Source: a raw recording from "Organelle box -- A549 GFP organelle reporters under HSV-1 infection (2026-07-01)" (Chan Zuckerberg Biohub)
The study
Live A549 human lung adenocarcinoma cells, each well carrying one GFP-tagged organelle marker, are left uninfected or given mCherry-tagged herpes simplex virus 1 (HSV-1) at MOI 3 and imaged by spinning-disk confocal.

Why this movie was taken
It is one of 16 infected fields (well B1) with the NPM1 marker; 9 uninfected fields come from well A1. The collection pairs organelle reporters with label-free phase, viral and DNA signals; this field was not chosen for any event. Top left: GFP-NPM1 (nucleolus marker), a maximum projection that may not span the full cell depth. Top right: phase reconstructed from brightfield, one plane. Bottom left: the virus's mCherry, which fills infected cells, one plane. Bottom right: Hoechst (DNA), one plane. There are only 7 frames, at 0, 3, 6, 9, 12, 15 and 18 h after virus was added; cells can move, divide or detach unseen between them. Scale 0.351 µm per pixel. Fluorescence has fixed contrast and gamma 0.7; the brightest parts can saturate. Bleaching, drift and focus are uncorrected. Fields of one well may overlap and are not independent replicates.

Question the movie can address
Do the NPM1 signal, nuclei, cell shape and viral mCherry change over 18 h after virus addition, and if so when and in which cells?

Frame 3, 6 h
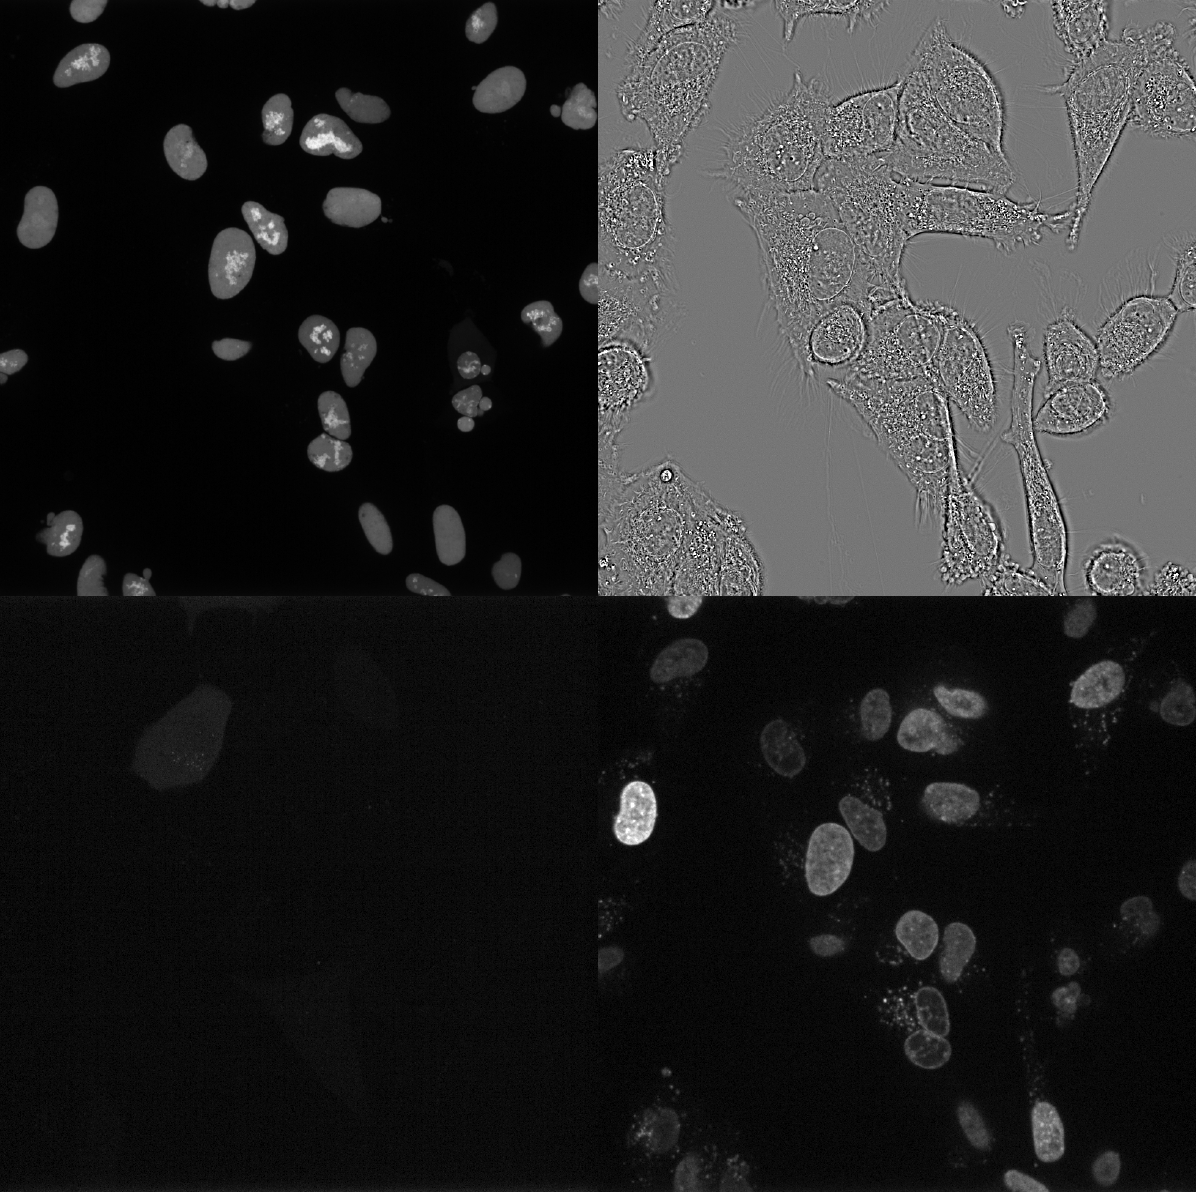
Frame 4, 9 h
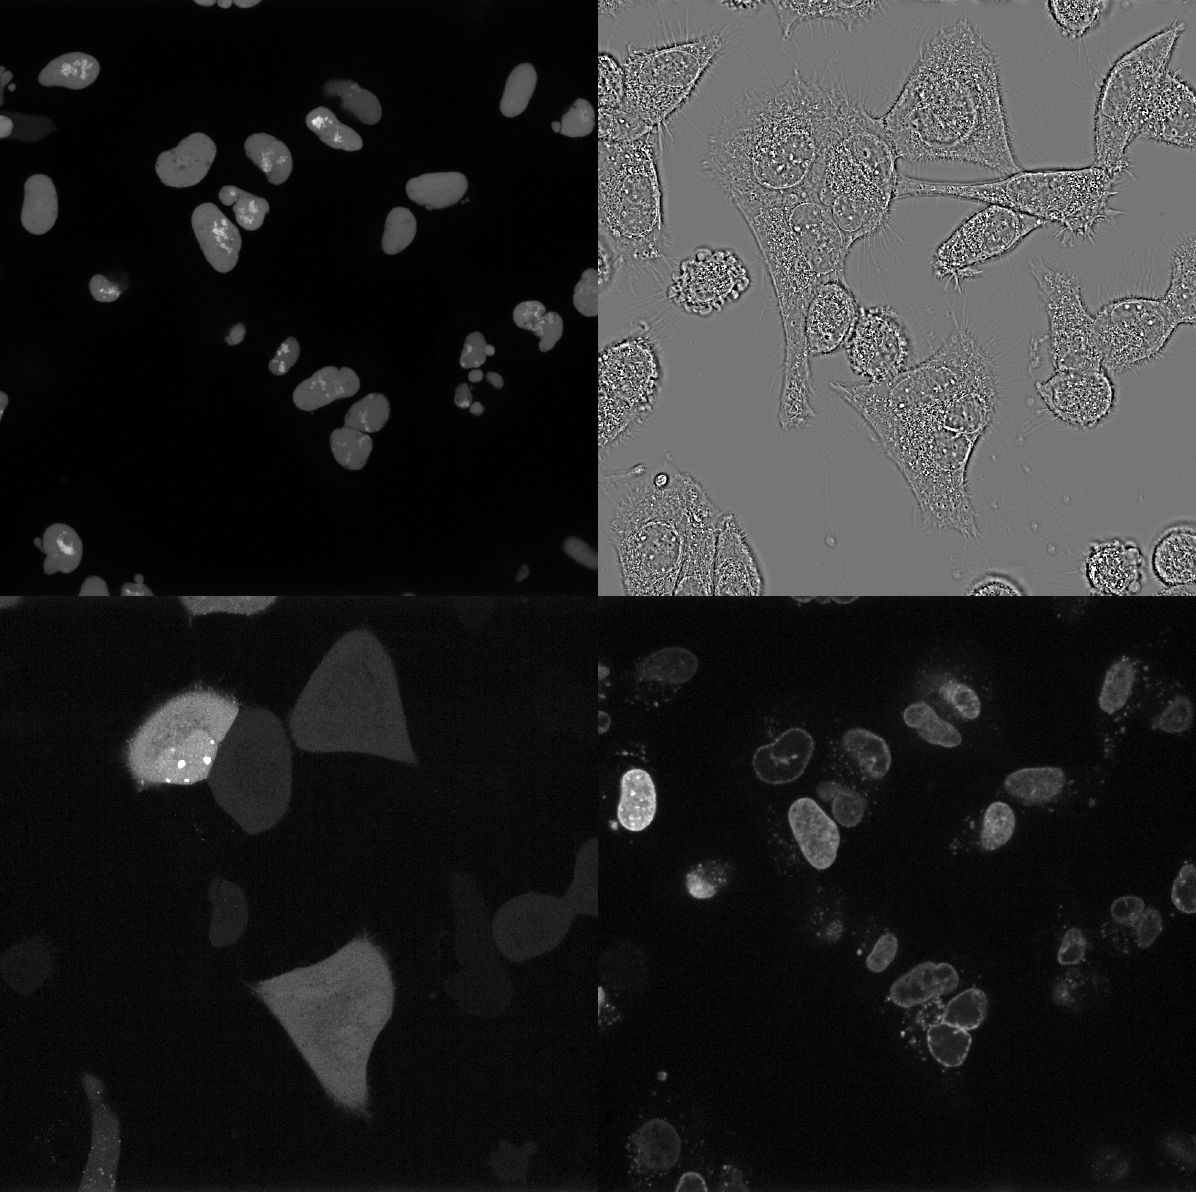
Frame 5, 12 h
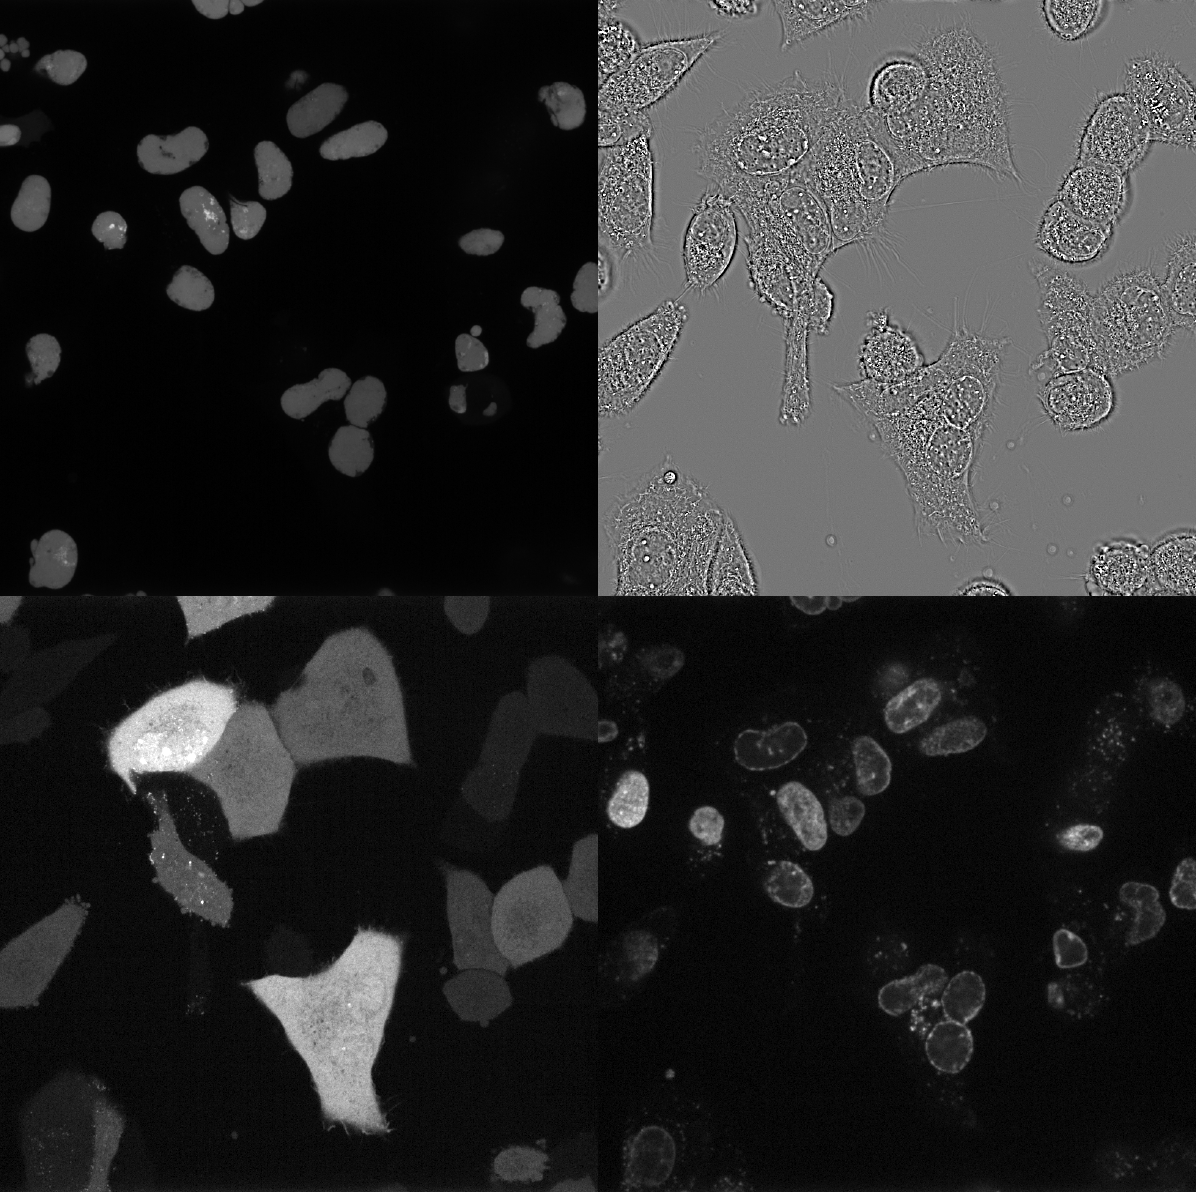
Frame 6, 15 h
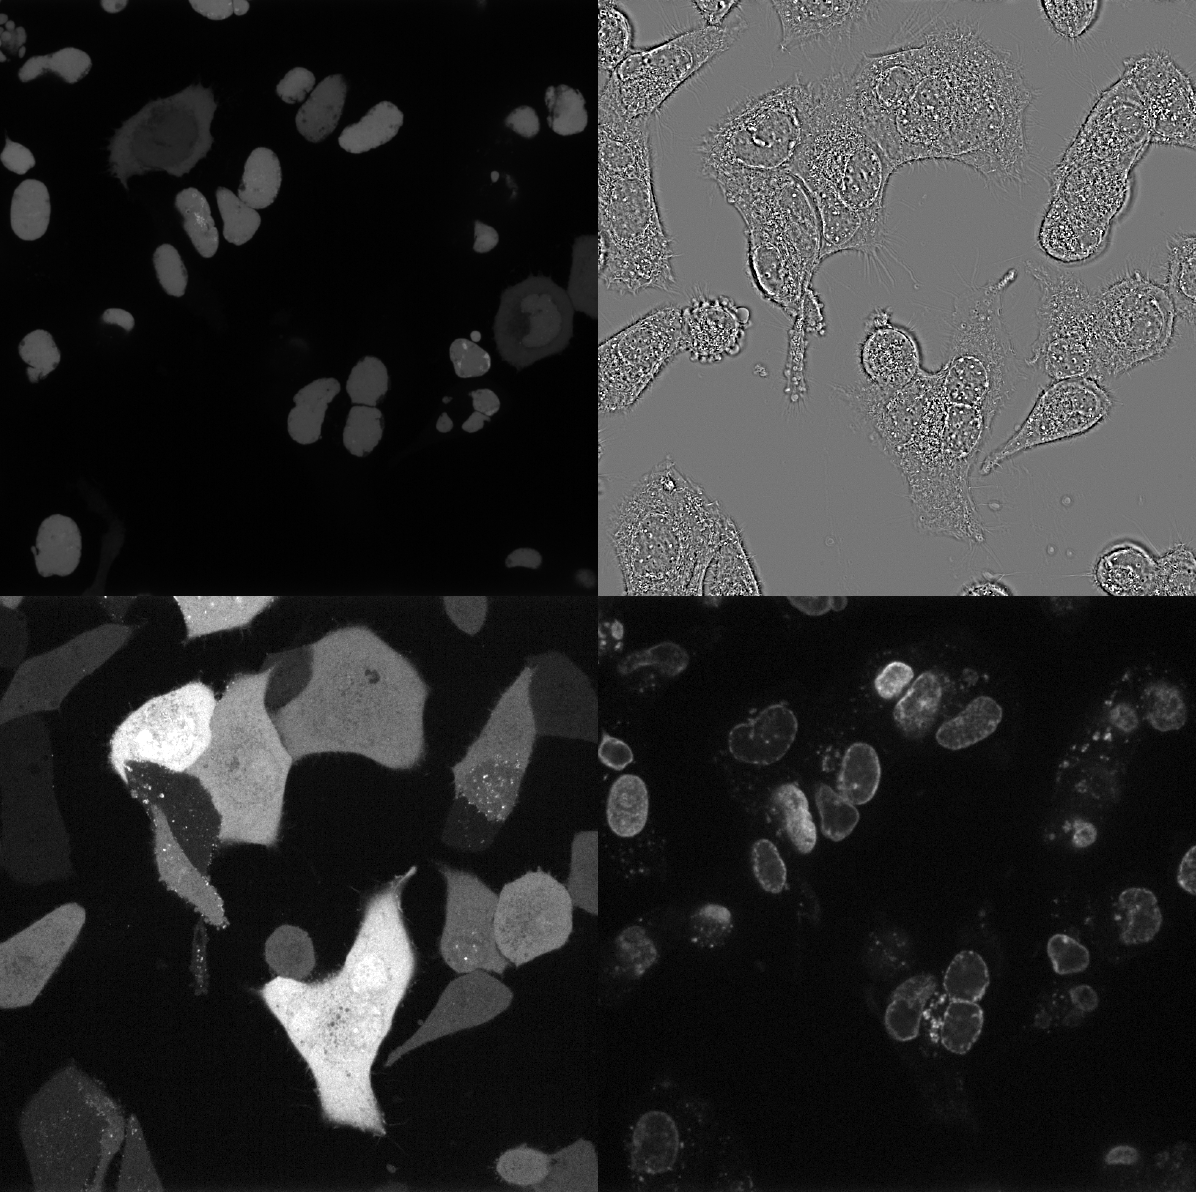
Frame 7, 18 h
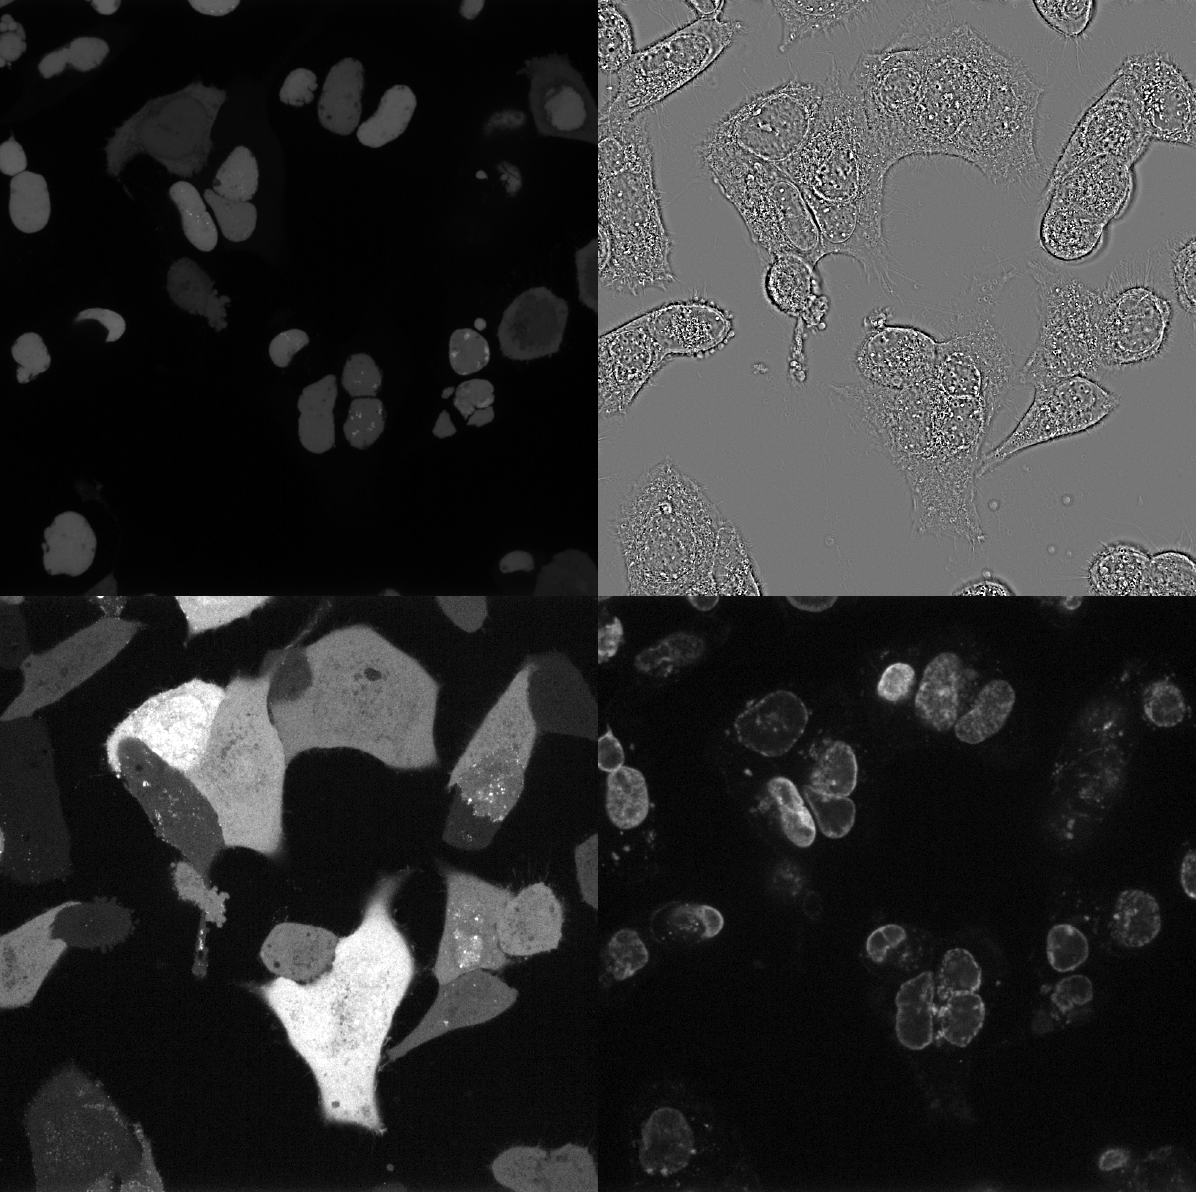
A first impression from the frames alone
NPM1 escapes into the cytoplasm of interphase-like infected cells without following reporter level. Seen: GFP-NPM1 fills the cytoplasm of the first positive cell and the rounded cell at right, and their nuclei end up darker than the cytoplasm. A faintly mCherry-positive cell at upper right also leaks, while the very bright triangular cell keeps NPM1 nuclear through 18 h. Hoechst still outlines a nucleus in the leaking cells that retain one. A nucleus darker than its cytoplasm is hard to explain by passive equilibration alone, which would tend to even the signal out. Inference: there may be altered import or export, cytoplasmic retention, or volume exclusion by viral compartments, in addition to or instead of envelope rupture.

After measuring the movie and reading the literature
Infected nuclei spill NPM1; some look emptier
Late after herpes virus was added, some cells lost the nucleolar protein NPM1 from the nucleus into the whole cell, whatever their level of the viral red marker, and in 8 of 16 measurable leaking cells the nucleus was at some point dimmer than the cytoplasm; why is untested.

What is missing comes first: no envelope marker, NLS reporter, inert large probe, transport block or single GFP planes were available, so cause is untested. What follows is about where NPM1 is.

NPM1 normally sits in the nucleolus. In this infected well it first spreads through the nucleus; later, individual cells fill with it. That leak is real. In the first mCherry-positive cell the GFP area grew from 2560 to 6976 pixels between 12 and 15 h while its projected sum went only from 45.4k to 43.4k. The right cell was less clean: 34.9k, 29.3k, 24.2k. Both keep a Hoechst-outlined nucleus without a mitotic figure.

The claim that nuclei end darker is partly right. The first cell read 0.69 at 15 h but 0.93 at 18 h; the right cell went from 1.65 to 0.61, its edge neighbour from 1.13 to 0.59; the upper-right cell was still 3.04. Over four infected fields, 8 of 16 measurable leaking cells inverted at some frame, and this held under six mask settings; at 18 h it was 6 of 14. In the eight, mCherry ratios were 0.91-1.21. Ratios did not move one way: four cells fell, one fell and returned, five rose or stayed near 1. Both inverted cells seen again had moved towards 1, so inversion may be transient.

Maximum projection cannot produce the leak and would brighten, not darken, the nucleus; with rounding it could still distort the ratio.

Leakage did not follow reporter level: 17 leaking cells against 68 non-leaking nuclei, AUC 0.42, p=0.32, not independent. The triangular cell kept NPM1 nuclear at near-maximal mCherry, but has several nuclei.

All three other infected fields show leak and inversion, from one well. In two uninfected fields most cytoplasmic GFP came from dividing or newly divided cells. One interphase cell and one lobed cell also leaked, with nuclei 2.3-5.2 times brighter than cytoplasm. Leak is therefore not unique to infection; inversion in a non-mitotic nucleus was seen only with virus, in a small sample.

The likeliest cause is late failure of the nuclear barrier. The nearest opened paper, PMC6584977, shows dilated pores and envelope breakdown at 12-16 h; NPM1 dispersal by HSV-1 is known (PMC3019417). The reader's view that passive equilibration must even the signal is too strong: a large oligomer in a crowded nucleus can settle below one. That is inference, and retention or altered transport stays open. I call it a new case of a known kind. The archive's 3D stacks, an NLS reporter and a large inert probe would decide it.

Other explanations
1. Altered import or export, or cytoplasmic retention, with or without an intact envelope: about 25%. For: inversion in 8 of 16 leaking cells with mCherry N/C 0.91-1.21; NPM1 shuttles and binds HSV US11 (PMC4704560, abstract). Against: no transport test, and both inverted cells seen again moved towards 1. Not excluded.

2. Projection. It cannot make the leak. Cytoplasm above or below a nucleus raises the nuclear value in a maximum projection, so the reader's proposed refutation acts in the wrong direction. It can change the size of the ratio: GFP is a maximum projection and mCherry one plane, and rounding thickens cytoplasm (right cell area 5226 to 4057 px). The flat first cell still reads 0.69-0.71. About 15% that projection or shape explains much of the inversion.

3. Mitosis or recent division: under 5% for the named cells; clear plates or daughter pairs explain most control cases.

4. Dying cells: about 10%, may overlap with barrier loss. Some leakers round and shrink; no death marker.

5. Spontaneous rupture unrelated to virus: a real background. One control interphase cell (N/C 5.2, 3.5) and one lobed control cell (2.33) leaked. Neither was inverted.

6. mCherry bleed-through: excluded by the triangle.

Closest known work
Nearest: PMC6584977 (opened, passages). Electron microscopy of HSV-1 in Vero cells at 12-16 h: dilated pores, holes and envelope breakdown. Same late window and a sufficient exit route; fixed cells, and the passages read show no host nuclear-protein leak.

PMC3019417 (opened, passages; short abstract): HSV-1 redistributes B23/NPM1, UL24 involved and sufficient. Same protein and virus; passages read do not mention cytoplasmic filling or inversion.

PMC13506004 (opened, passages): envelope breaks and DNA blebs 1-3 h after HSV-1 entry. Different time and cargo.

PMC5378911 (opened, passages): channels through marginalised chromatin; no leak in the passages read.

PMC4704560 (abstract only): NPM1 binds HSV-1 US11; biophysics.

Left as new: the live cell-by-cell filling of cytoplasm with NPM1, its lack of relation to reporter level, and an N/C below 1 in some cells. None was found in print in this limited search.

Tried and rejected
- First automatic ring included empty background; second merged touching neighbours. Replaced by a check and varied in a check.
- The other4 cell near (217,45) after 12 h has a neighbour-contaminated ring; other2 at 18 h uses small rings. Not used as support.
- My first report listed the cells that fell and left out those that rose or stayed flat; now included.
- The first reporter comparison used 14 leakers and omitted some; redone with 17, same result.
- A count of mid-grey objects mixes dim nuclei with leakers; used only to locate control cells, then classified by eye.
- Searches cover titles and abstracts; ten were used and none returned a live-cell description of the inversion.

